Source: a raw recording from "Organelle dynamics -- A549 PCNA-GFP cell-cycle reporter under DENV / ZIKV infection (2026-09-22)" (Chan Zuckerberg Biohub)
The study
A collection of live A549 human lung adenocarcinoma cells with endogenously tagged PCNA-GFP, uninfected or infected with Dengue or Zika virus at MOI 5, with 28 fields per condition, one well each (C2, C3, C4). It was made to follow a cell-cycle reporter and label-free cell appearance during infection. Cells were seeded at 70,000 per well and imaged in 3D on the mantis label-free and light-sheet microscope.

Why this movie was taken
It is one field of the Zika well (C4), not selected for what it shows, so it may be uneventful. Left: PCNA-GFP fluorescence (white), a reporter of S-phase replication foci. Right: label-free phase of the same field, one plane. Frames are 30 min apart, 91 in all, from 3 to 48 h after infection; virus was added before filming. Scale 0.227 µm per pixel. Fluorescence is a projection that may not span the full cell depth, reduced in size, with gamma 0.55 and fixed contrast; the brightest parts can saturate. Bleaching, drift and focus are uncorrected. No channel reports which cells are infected. Fields of one well can overlap, so they are not independent replicates.

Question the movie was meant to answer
How, if at all, do the PCNA signal, cell division, and cell shape and survival change over time in a Zika-exposed culture, compared with the uninfected and Dengue wells?

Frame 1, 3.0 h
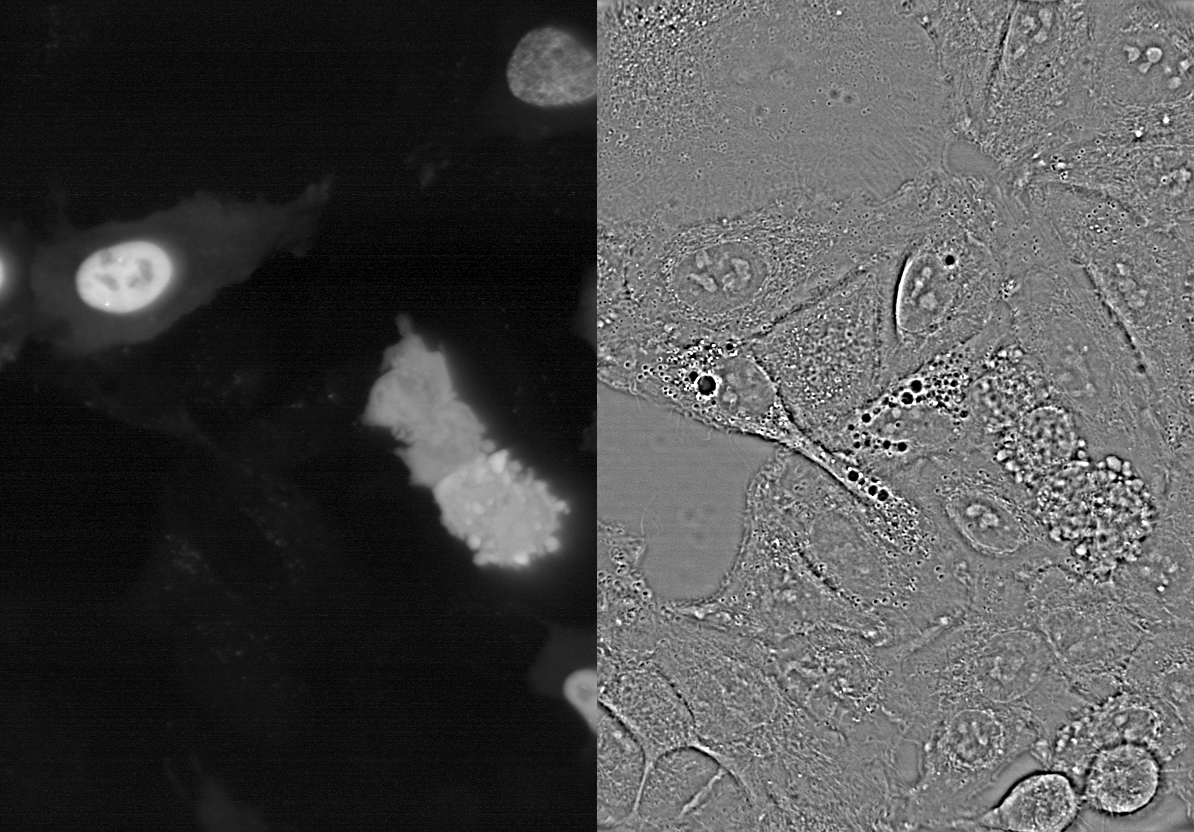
These A549 lung epithelial cells form a patchy, spread monolayer. PCNA is the sliding clamp that tethers DNA polymerase to its template. It is typically diffuse in the nucleus in G1 and G2, gathers into replication foci in S phase, and disperses through the cell in mitosis when the nuclear envelope breaks down. Zika, a flavivirus, replicates on remodelled ER in the cytoplasm, so any effect on division or survival would be indirect, through stress, innate signalling or death pathways.

Most cells look intact, with flat bodies and clear nucleoli, but few carry detectable PCNA-GFP, so the reporter speaks for a minority. One cell holds strong, mostly even nuclear PCNA that spares its nucleoli and has a few bright specks. Another nucleus, near the upper edge, is mottled, possibly in S phase, and two more labelled nuclei are cut off at the left and lower right margins. Two adjoining granular cells, one heavily blebbed, show signal throughout with no distinct nucleus. They may have just left mitosis, when PCNA is still dispersed and the cortex blebs, or they may be dying; one frame cannot separate these. In other work Zika-induced death usually takes a day or more, so damage at 3 h would probably have another cause. Two rounded, unlabelled cells near the lower edge could be mitotic or detaching. Droplet- or vacuole-rich cells are also already present, making this a mixed baseline.

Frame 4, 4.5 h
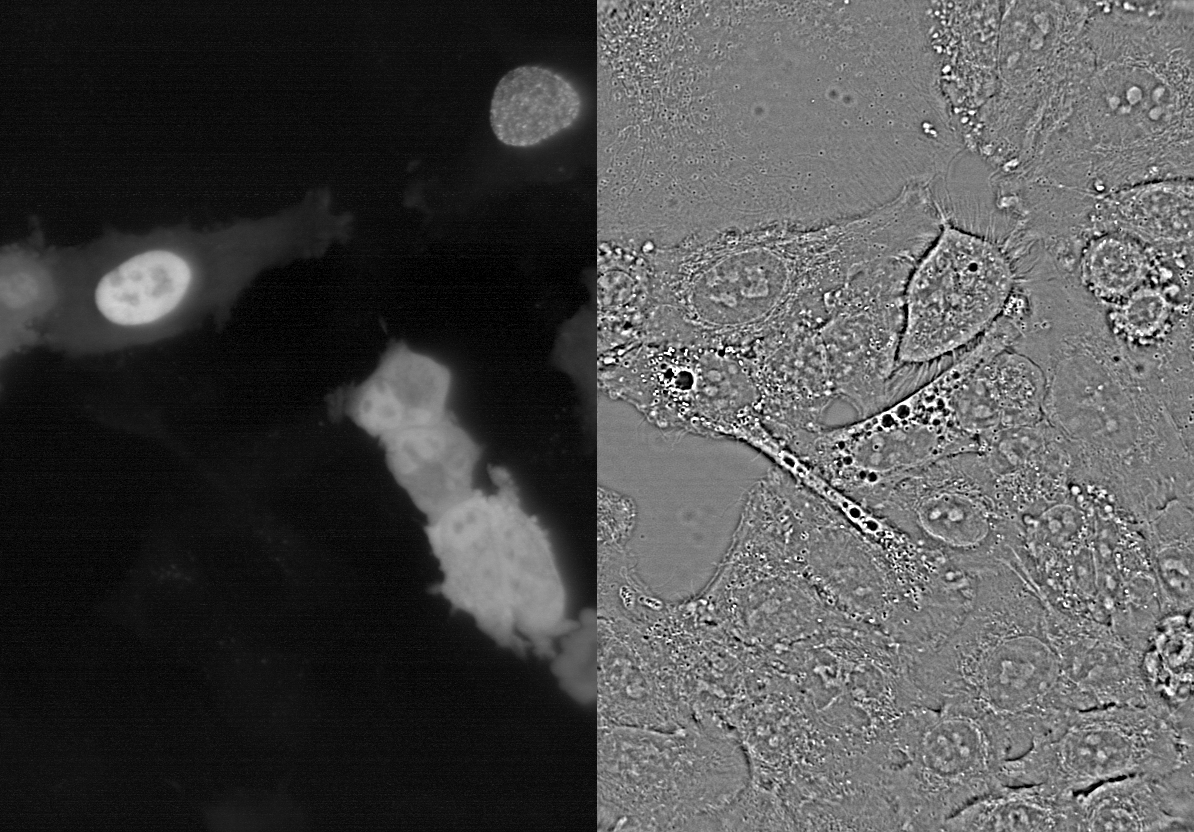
The culture is dividing briskly, and the granular, labelled cells behave as if they had just left mitosis: their blebs retract, they spread, and nucleoli become discernible. Division itself was not seen, but dying cells would not be expected to respread. Their signal still fills the cytoplasm without clear nuclear enrichment, so PCNA re-import may be incomplete. Two other labelled cells, cut by the left and lower right margins, abruptly lose their bright nuclei by 3.5 and 4.0 h and then show blebbed, rounded bodies with dispersed PCNA, probably two more mitoses.

Between the granular cells and the bright-nucleus cell, an unlabelled flat cell gives way to two small rounded cells within half an hour, which then flatten. Near the right edge, a smooth sphere at 4.0 h becomes a pair by 4.5 h. The earlier rounded pair near the lower edge also respreads, probably as daughters. A cell beside the vacuolated one contracts onto retraction fibres, possibly entering mitosis.

The upper mottled nucleus now shows finer, sharper PCNA foci, supporting S phase, while the bright nucleus loses its specks, possibly passing from late S into G2. No Zika effect is evident yet.

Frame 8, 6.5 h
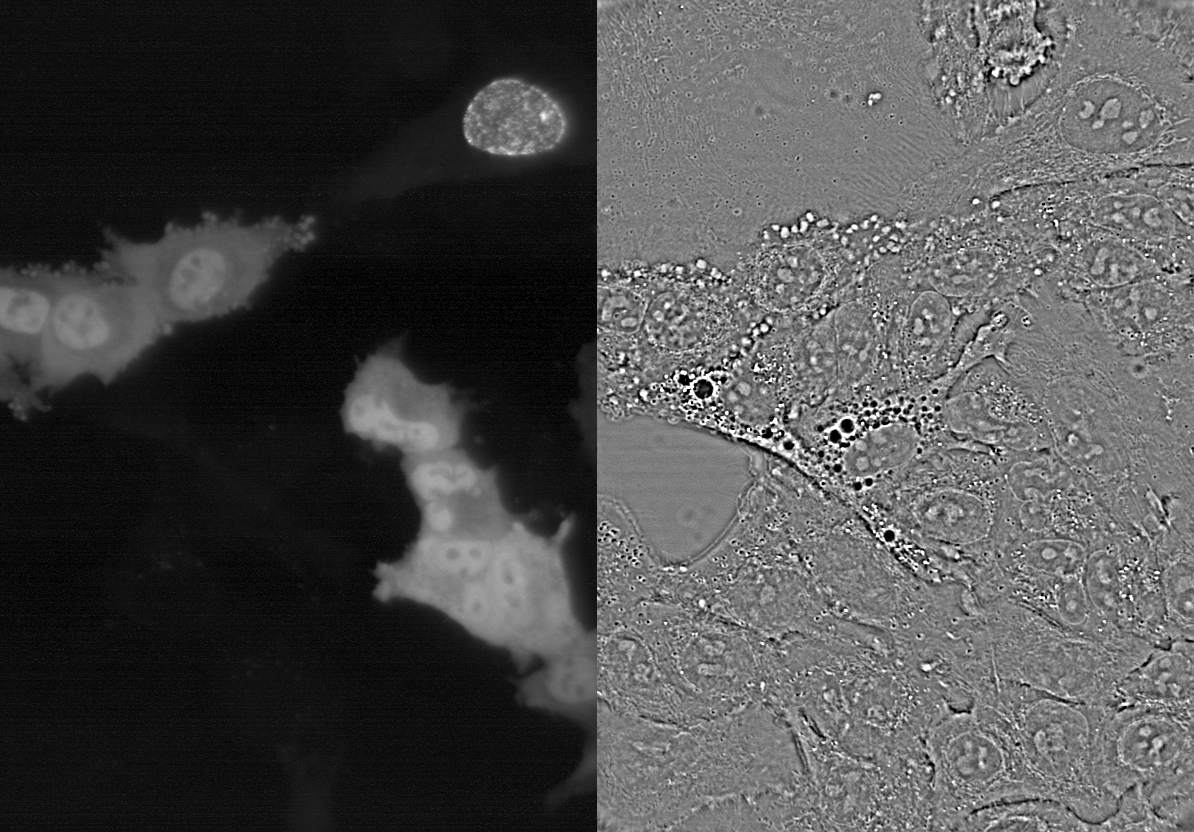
The bright-nucleus cell divides, confirming that it was in G2 at 4.5 h. By 5.0 h the cell has contracted and PCNA fills it almost evenly, as expected once the nuclear envelope breaks down; by 5.5 h it has become two rounded daughters. By 6.0 h both are respreading with PCNA concentrated again in nuclei that exclude it from nucleoli, so envelopes have re-formed and import has resumed, though much PCNA remains cytoplasmic. That rapid recovery weakens my idea that slow re-import explains the granular labelled cells: their nuclei are clearer now, but strong cytoplasmic signal has persisted for hours, perhaps from unusual reporter expression or autofluorescence.

The unlabelled cell on retraction fibres also divides by 5.0 h, and its daughters soon flatten. A cell at the upper edge rounds up at 6.5 h, possibly entering mitosis. The S-phase nucleus develops brighter, coarser foci, some along its rim, consistent with replication shifting toward later-firing heterochromatin. The Zika-exposed culture is still cycling, with no clear death.

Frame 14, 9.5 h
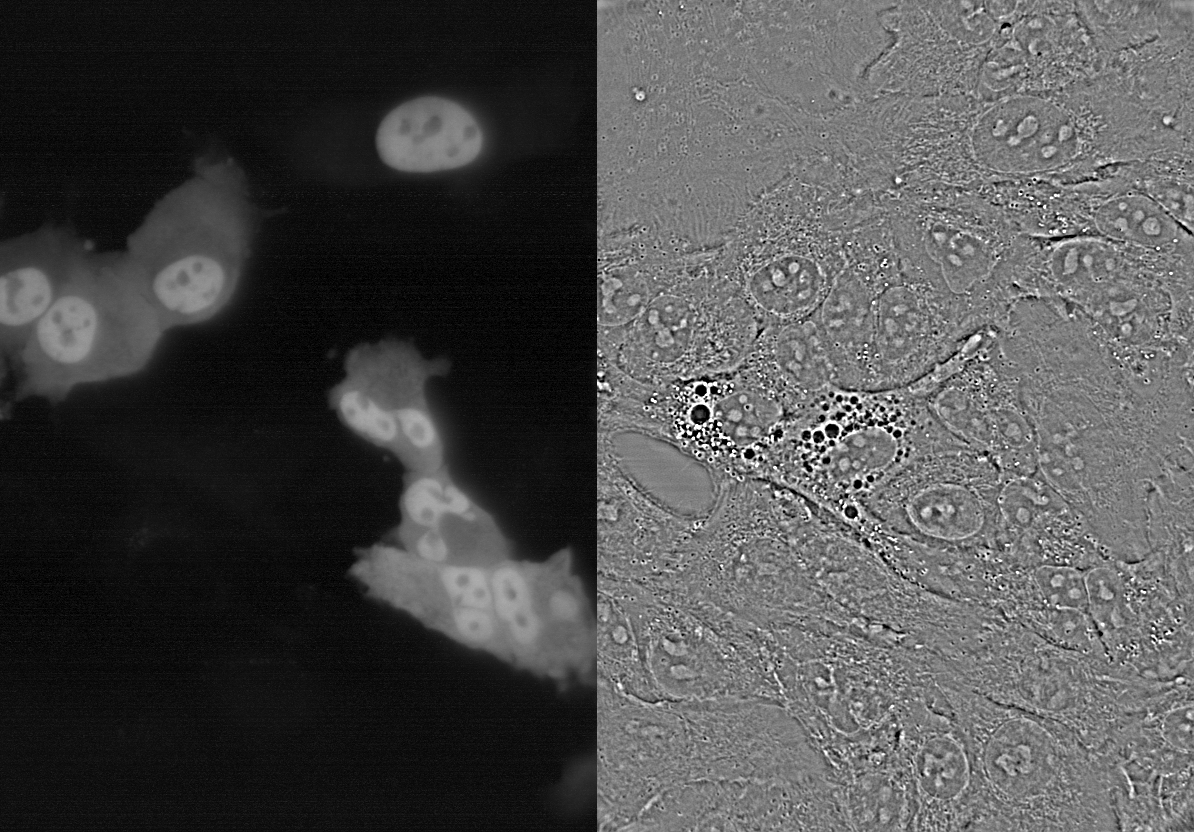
The upper PCNA-positive cell finishes S phase, confirming the replication pattern followed so far. Its foci coarsen into fewer, larger clusters by 8.0 h, consistent with clamps concentrating on late-replicating heterochromatin. At 8.5 h isolated foci stand over a rising diffuse background, and by 9.0 h PCNA is almost even except in the nucleoli. Clamp unloading as the last forks finish would explain this switch and place the cell in early G2.

The other labelled cells increasingly concentrate PCNA in nuclei with dark nucleoli, which makes autofluorescence an unlikely main source and revives slow nuclear import, perhaps after mitosis. Several of the lower cells have lobed or closely paired nuclei; some may be binucleate, although their boundaries are unclear.

The rounded upper-edge cell flattens, leaving what look like paired nuclei, so it probably divided. The left labelled cells lose marginal blebs and extend a lamella, while neighbours narrow the gap beside the vacuolated cells. Replication and spreading continue without clear death.

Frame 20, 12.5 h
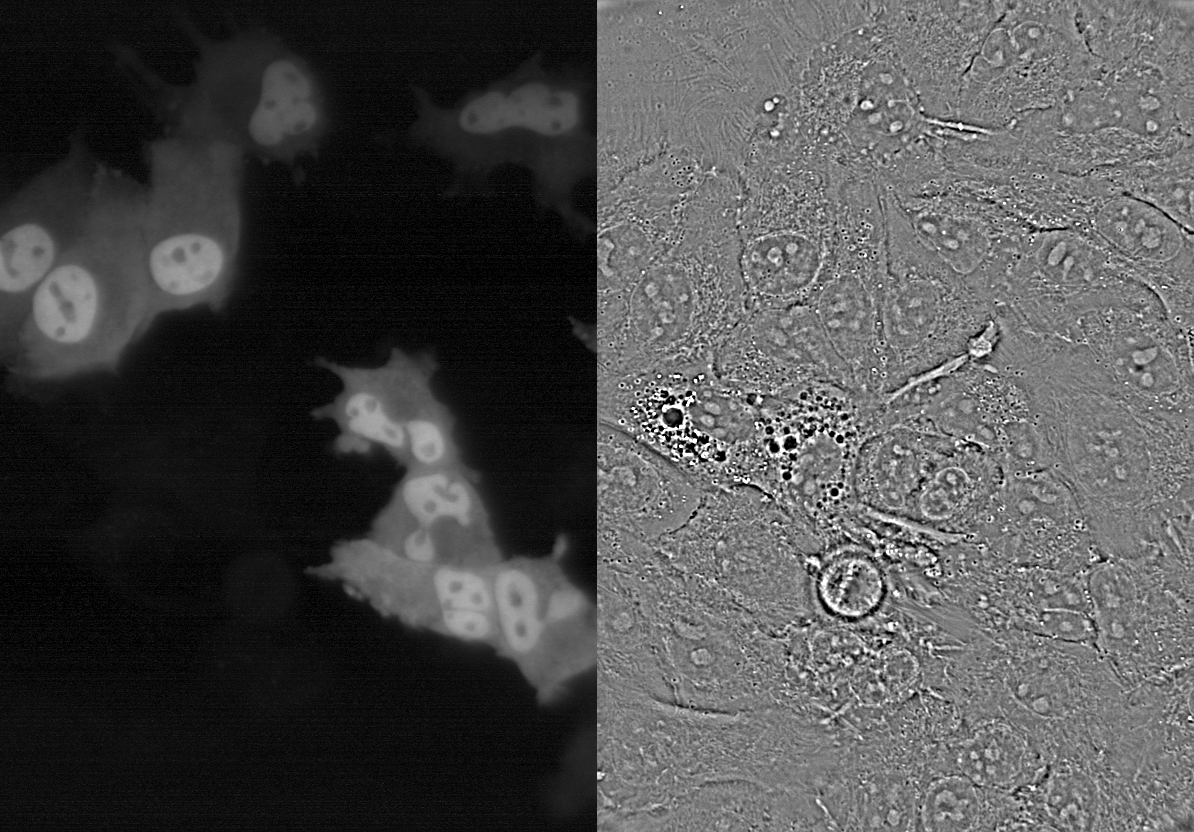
The PCNA-positive cell followed through S phase now divides, confirming it was in G2. Its nucleus is still intact at 10.0 h. By 10.5 h the cell is round, PCNA fills it, and a faint darker bar suggests a chromosome plate excluding the clamp. Two elongated daughters are separating at 11.0 h, and nuclei with PCNA-free nucleoli re-form over the next hour. Foci vanished between 8.5 and 9.0 h, so with frames half an hour apart G2 lasted about 1 to 2 h, short but not exceptional for cultured cells. The daughters' nuclei are dimmer than the mother's, as expected when the pool is halved and partly cytoplasmic.

Three weakly labelled neighbours also round up and divide, including one beside the vacuolated cells, and another is in metaphase at 12.5 h. Rounded cells show faint discs, so some "unlabelled" cells may carry little PCNA-GFP, or thickness may reveal autofluorescence.

The other bright cells show no replication foci. Neighbours close the gap beside the vacuolated cells. I see no death or mitotic block attributable to Zika.

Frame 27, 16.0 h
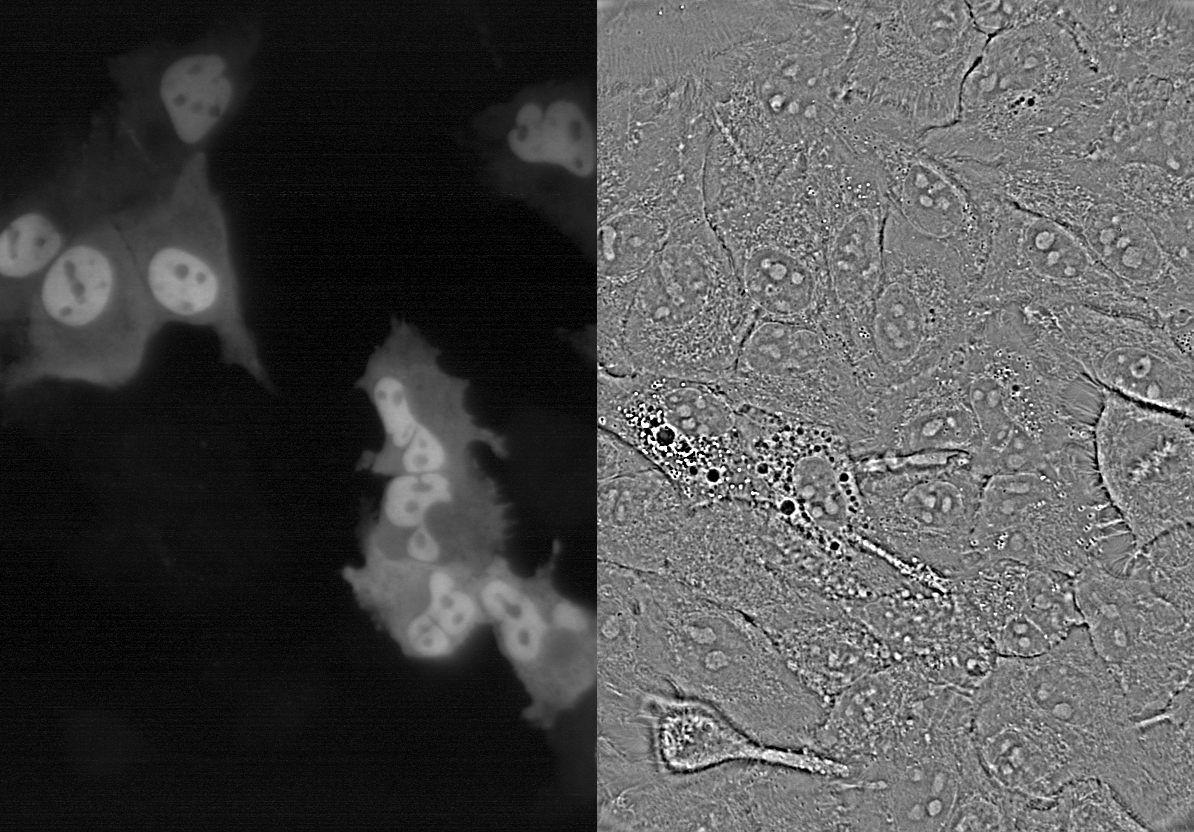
The cell in metaphase at 12.5 h completes mitosis normally. By 13.0 h it is a blebbing, granular pair below the vacuolated cells, and the daughters flatten over the following hour, so the spindle checkpoint and cytokinesis still work. At 16.0 h, a broad cell at the right edge has pulled back onto retraction fibres around an irregular central bar, probably condensed chromosomes aligning. A second cell, near the lower edge, contracts within half an hour into a teardrop with a long tail; it may be rounding for mitosis, migrating or detaching.

The PCNA-bright nuclei stay even and without foci, consistent with G1 in the known daughters. The lower labelled cells lengthen and spread, yet their lobed, closely packed nuclei persist, favouring stable multinucleation, perhaps from an earlier mitotic error. One nucleus curves around a rounded, PCNA-poor zone that is clearer by 16.0 h. Zika can form juxtanuclear ER factories in other work, but Golgi or a vacuole could look similar. I still see no death clearly attributable to infection.

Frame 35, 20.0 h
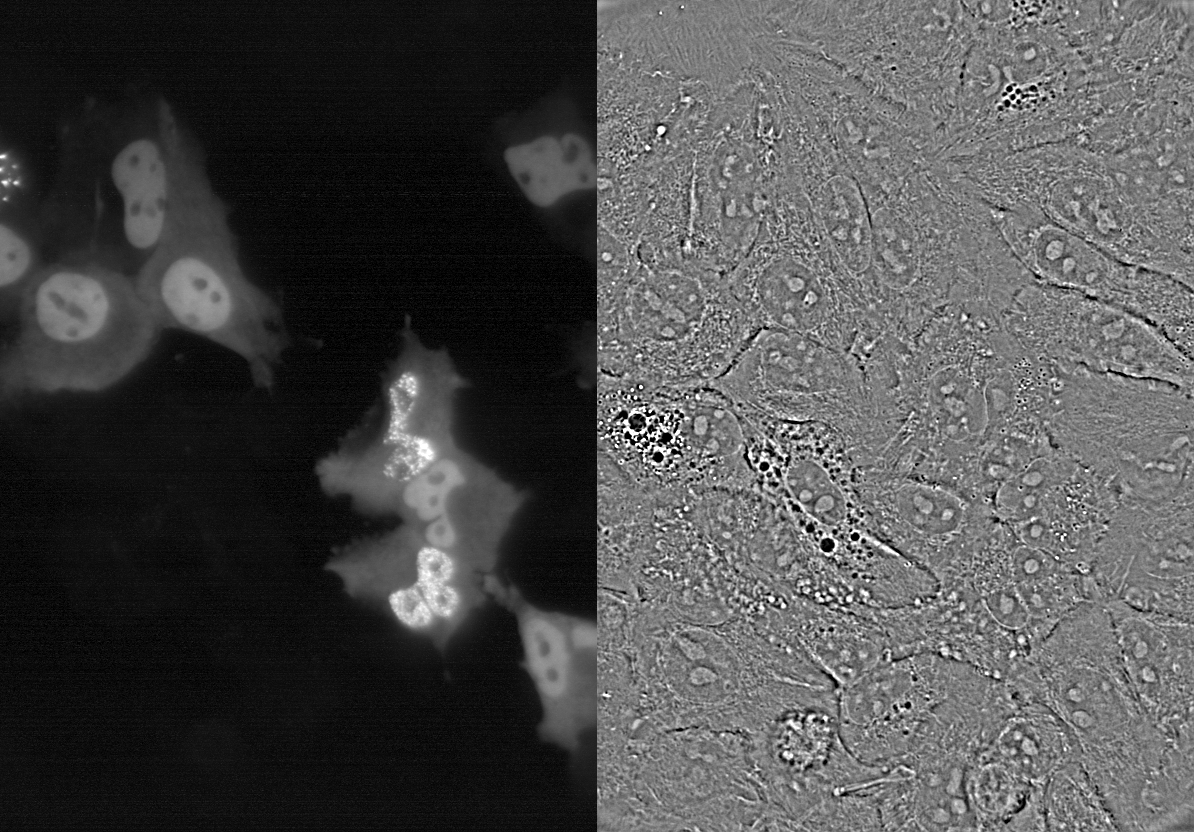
The lower PCNA-labelled cells start replicating DNA, one nuclear pair at a time. The lowest pair is even at 16.5 h, but both nuclei are full of bright foci by 17.0 h, as expected when clamps load at newly fired origins. The uppermost pair switches together between 19.5 and 20.0 h, while the middle pair stays even. Synchrony within pairs fits binucleate cells, whose nuclei share S-phase activators; staggered timing suggests at least three separate cells. If they exited mitosis shortly before 3 h, G1 lasted roughly 14 to 17 h. The known daughters stay even, probably still in G1. A cell entering at the left edge carries a few large foci, suggesting late S.

The right-edge cell in metaphase at 16.0 h gives way to blebbing, respreading cells by 17.0 h, so it probably divided. Beneath the vacuolated cells, another cell is round with a central bar at 16.5 h and is replaced by granular, spreading cells by 17.0 h, again probably a division. The unlabelled teardrop cell blebs at 16.5 h and shrinks into a compact granular body, so it was probably dying, the clearest death so far. One death cannot be tied to Zika. The curved nucleus still borders its PCNA-poor zone.

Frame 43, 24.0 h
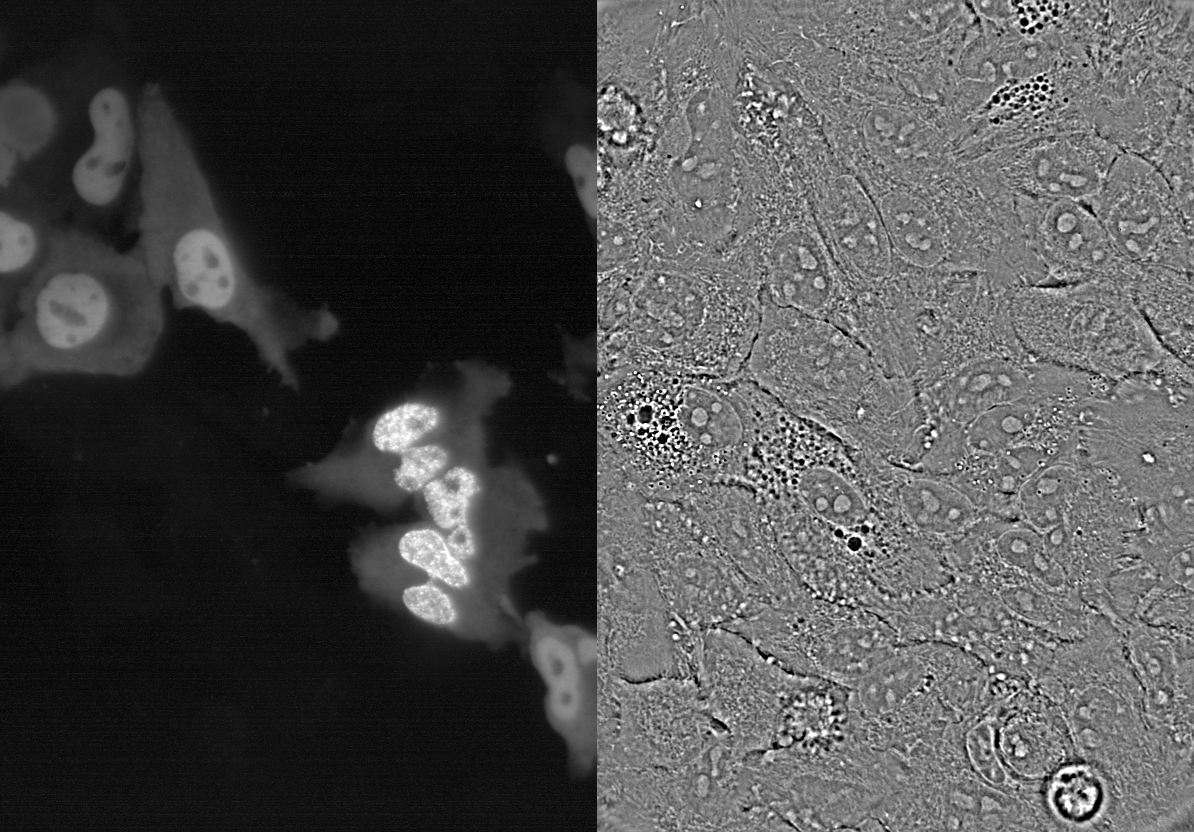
The last nuclear pair in the main lower PCNA-labelled group starts S phase: it is even at 20.5 h, and both its unequal nuclei carry foci by 21.5 h. This third synchronous switch strengthens the case for binucleate cells sharing S-phase activators. All three pairs keep replicating through 24.0 h as their foci become denser and finer. Several nuclei broaden and brighten, consistent with PCNA accumulation and nuclear growth. The lowest pair has spent about 7 h in S phase. Their labelled neighbour toward the right edge, also with closely packed nuclei, stays free of foci, so the group is not moving as one. The known daughters still lack foci, the older pair about 18 h after division, so G1 is long or they have paused, with or without virus.

The left-edge cell loses its late-S foci by 20.5 h. Its bright nucleus fades by 22.5 h and the cell is a sphere with dispersed PCNA by 23.0 h, about 2 to 2.5 h after S phase ended. Blebbing at 24.0 h suggests late mitosis, although death remains possible. Near the lower edge, a granular, blebbing cell appears at 22.5 h and becomes a smooth sphere, probably dying and swelling. The earlier dead cell's remnant persists. Continued replication argues against a culture-wide Zika-induced S-phase block.

